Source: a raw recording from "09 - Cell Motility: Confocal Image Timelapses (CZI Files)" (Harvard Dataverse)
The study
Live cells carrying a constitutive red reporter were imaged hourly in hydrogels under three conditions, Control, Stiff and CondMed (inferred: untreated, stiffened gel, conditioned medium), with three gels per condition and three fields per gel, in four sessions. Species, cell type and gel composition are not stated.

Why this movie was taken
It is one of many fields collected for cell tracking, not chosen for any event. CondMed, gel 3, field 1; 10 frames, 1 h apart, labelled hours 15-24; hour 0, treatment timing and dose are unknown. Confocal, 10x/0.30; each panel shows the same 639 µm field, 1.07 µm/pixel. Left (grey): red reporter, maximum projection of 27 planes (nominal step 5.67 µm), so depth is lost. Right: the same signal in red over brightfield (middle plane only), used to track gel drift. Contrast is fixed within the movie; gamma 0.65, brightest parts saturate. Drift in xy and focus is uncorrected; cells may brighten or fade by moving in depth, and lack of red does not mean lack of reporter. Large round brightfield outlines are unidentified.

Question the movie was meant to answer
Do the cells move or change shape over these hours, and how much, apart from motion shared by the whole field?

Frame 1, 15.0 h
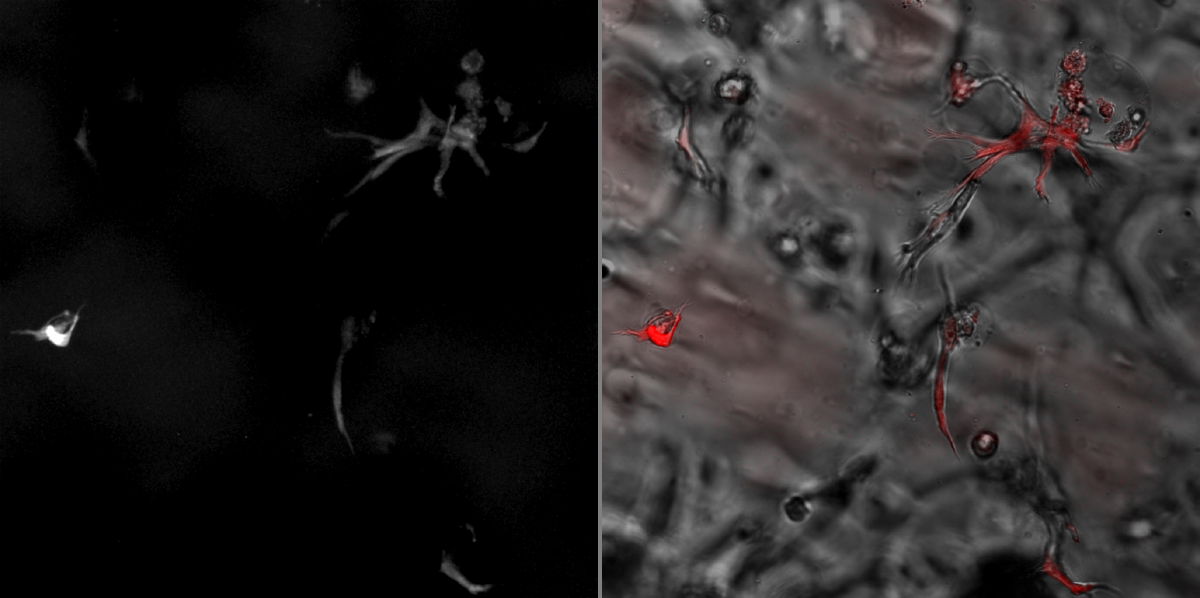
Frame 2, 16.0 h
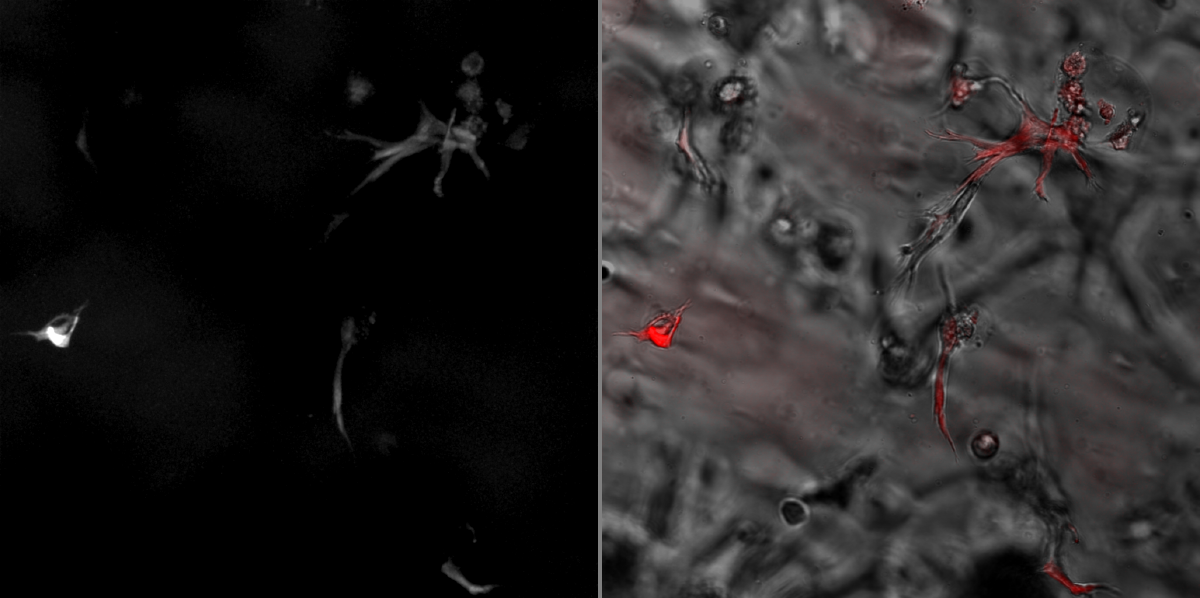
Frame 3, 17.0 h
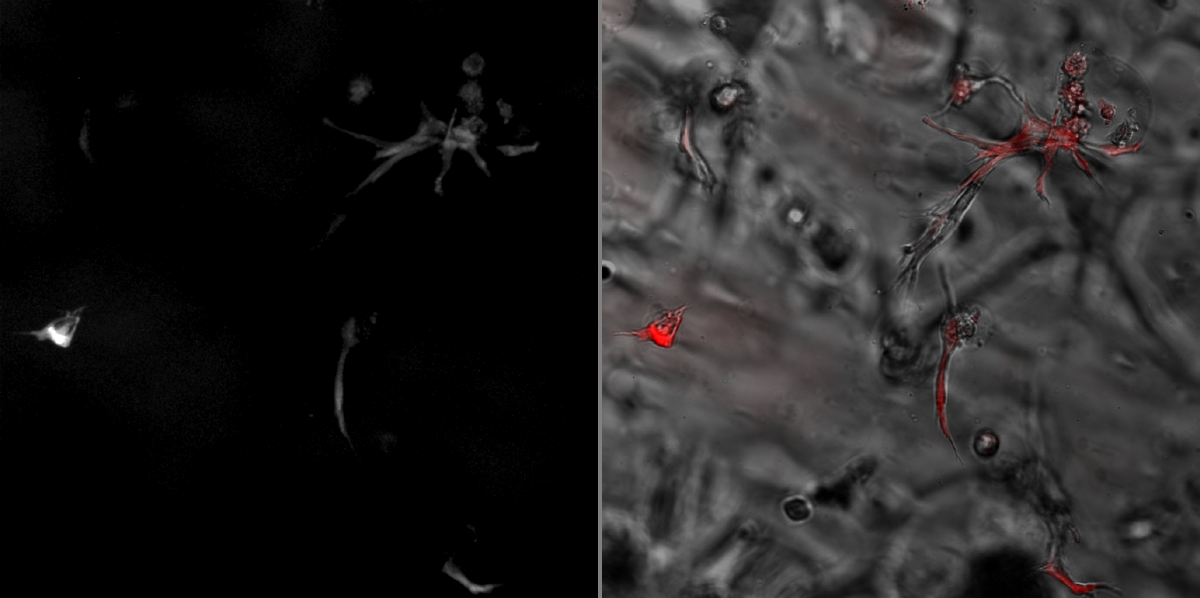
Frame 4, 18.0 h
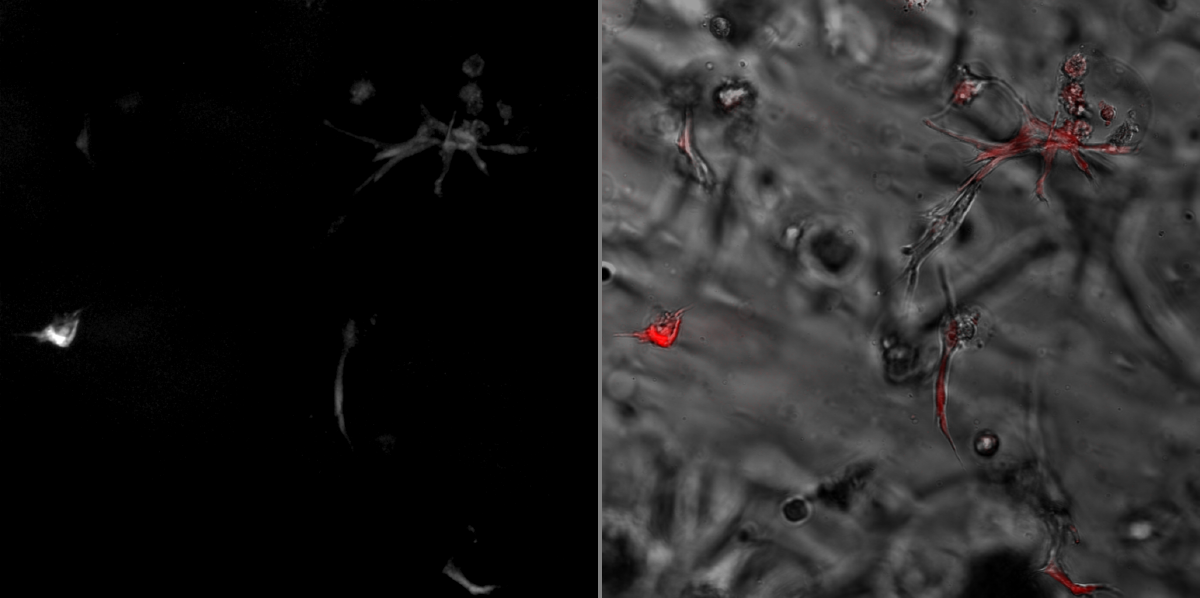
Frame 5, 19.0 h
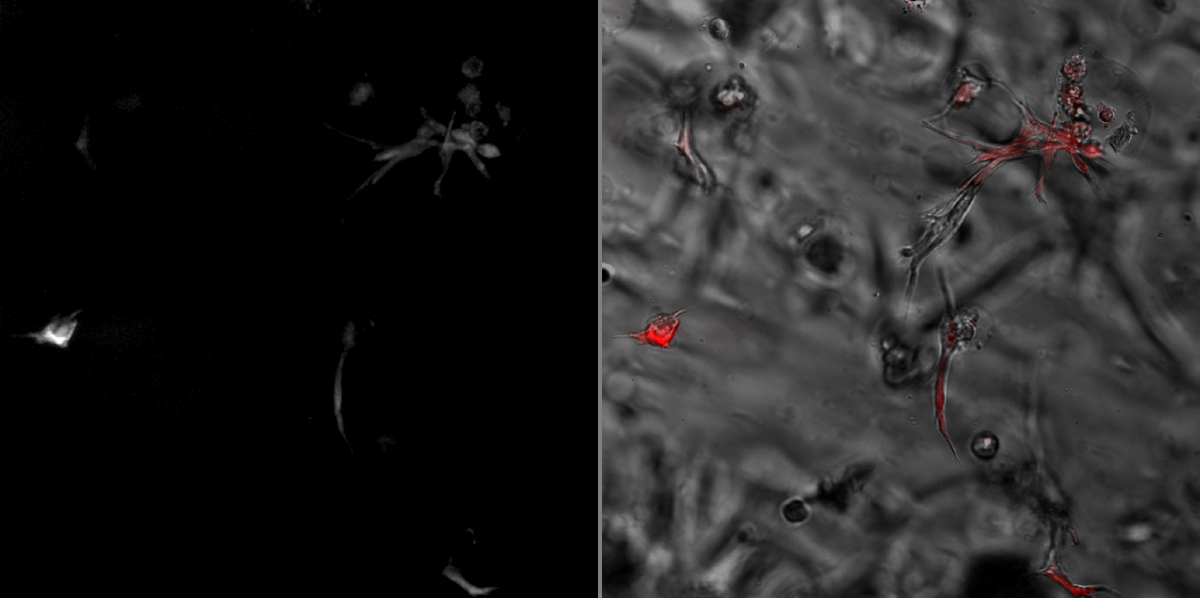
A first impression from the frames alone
A small labelled body shuttles along one path and gathers at alternate ends. Seen in frames: the body gathers outward on the granular mass at 16 h and 21-22 h, gathers inward against the branched cell at 19 h and 24 h, and is stretched between these ends at 17-18 h and 20 h. The earlier notes estimate hourly steps of up to about 24 µm and a total path of at least 110 µm, while the large cells nearby keep their bodies in place. Inference: two-ended grip and release along a pre-made track would do this, in either a small cell or a motile cell fragment. The alternative is cytoplasm sloshing along a thin arm of the branched cell. Detached motile protrusions have been described in other 3D cultures. A body repeatedly reversing between two fixed stations is unusual beside anchored cells. Hourly sampling cannot establish a period.

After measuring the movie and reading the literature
A small body moves in, out and in
Beside one large branched cell that stays put, one small fluorescent body moves in, out and in again over nine hours; it is probably a separate crawling cell, but an arm of the large cell is not ruled out.

In one of one such event, beside one branched cell, a small red body changes position while its neighbours do not. It lies outward at 15 h, stretches to 58 µm by 18 h, is compact against the branched cell at 19 h, stretched again at 20 h, dim on a granular mass at 21-22 h, and a 23 x 18 µm blob beside the branched cell at 24 h.

Two tests came out against the finding as worded. First, shuttling: there are 2 reversals in 9 steps, and random directions give a median of 3. The outer stops differ, and the 21-22 h position is off the earlier line, so neither a period, one path nor two fixed stations is shown. Second, separateness needs single planes or a nuclear label, which this projection cannot give.

What holds is displacement: 107 µm of path against 3-14 µm for five comparison objects after drift correction. Three frames are dim, but the seven bright ones alone go in, out and in over 78 µm. A maximum projection cannot easily create this, though it could join two bodies at different depths or hide motion in depth.

Is the body part of the branched cell? In 5 of 10 frames there is a labelled gap. However, 92-100% of the gap's pixels are clipped to black, brightfield shows structure across it in all 5 frames, and the two touch in red in the other 5. An adjoining arm also covaries with the body (r 0.57-0.92). I first cited the core's lack of correlation as evidence against flow; with other normalisations it ranges from -0.08 to 0.70, so I withdraw it. I also withdraw movement along the round outline: centroids lie 7-24 µm inside it.

A separate crawling cell is my best guess (about 60%), from its size, the gaps and the loss of outer contrast when it is inward. An arm that swells and shortens stands at about 25%. A fragment is not excluded (about 6%). Grip and release and a pre-made track are untested.

None of five other movies repeats it; one shows a cell that extends, retracts and later shifts once. The record reports no result, and no source paper was found. The nearest opened paper describes cancer cells reciprocating on fibroblast strings in collagen (PMC6342997); cells on short lanes also reverse (PMC7153896). Little is left as new: one possible further example in an unstated cell type. The original z-stack would decide separateness.

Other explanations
Arm of the branched cell that swells, shortens and refills: about 25%. For: thread in 5 of 5 gap frames, red contact in the other 5, covarying arm. Against: labelled gap in 5 of 10 frames; when the body is inward at 19, 23 and 24 h the outer-edge contrast falls to 7.6-8.3 from 13-15 at 15-18 h, near but above blank gel at 5.
Detached motile fragment without nucleus: about 6%. No test for or against except cell-like size.
Two bodies alternating, or depth and projection effects: about 9%. For: three dim frames, depth lost. Against: 7 bright frames still reverse, with five still comparison objects.
Drift, bleaching and repeated frames as the whole cause: rejected.
Handling of debris (a bright sphere by the mass is gone after 16 h): speculation.

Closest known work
PMC6342997 (passages opened; figures and videos not seen) is nearest: some cancer cells unable to leave a fibroblast 'showed reciprocating movement on a string of fibroblast' in collagen (Fig. 3d, Video 4). Same: a small body reversing beside an elongated cell in 3D gel. Differs: labelled two-cell-type co-culture; here cell type and separateness are unknown. Left as new: nothing established beyond one more possible example in another gel.
PMC7153896 (passages opened): MDA-MB-231 cells go pole to pole on 70-270 µm lanes, reversal about 100 min. Same: reversal under confinement. Differs: 2D pattern, 10 min sampling.
PMC12392504 (passages opened): model of cells hopping between two adhesive basins joined by a bridge, reproducing earlier MDA-MB-231 data. Two stations, but 2D.
PMC13743076 (abstract only): confinement-induced oscillatory keratinocyte migration.
Detached motile protrusions in 3D (first reader's lead): two searches found no direct match.

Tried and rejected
First segmentation caught an arm of the branched cell at 16, 21 and 22 h and gave a false 200-240 µm path; fixed with a frame-specific mask. 
Withdrawn from my first report: the core correlation of 0.12 as evidence against flow, because core r runs from -0.08 to 0.70 with normalisation; and movement along the edge of the round outline, because centroids lie 7-24 µm inside a rough circle fit. 
The last CondMed gel 2 field 2 segmentation failed and is not used. Summed signal is no mass balance: maximum projection, clipped display.

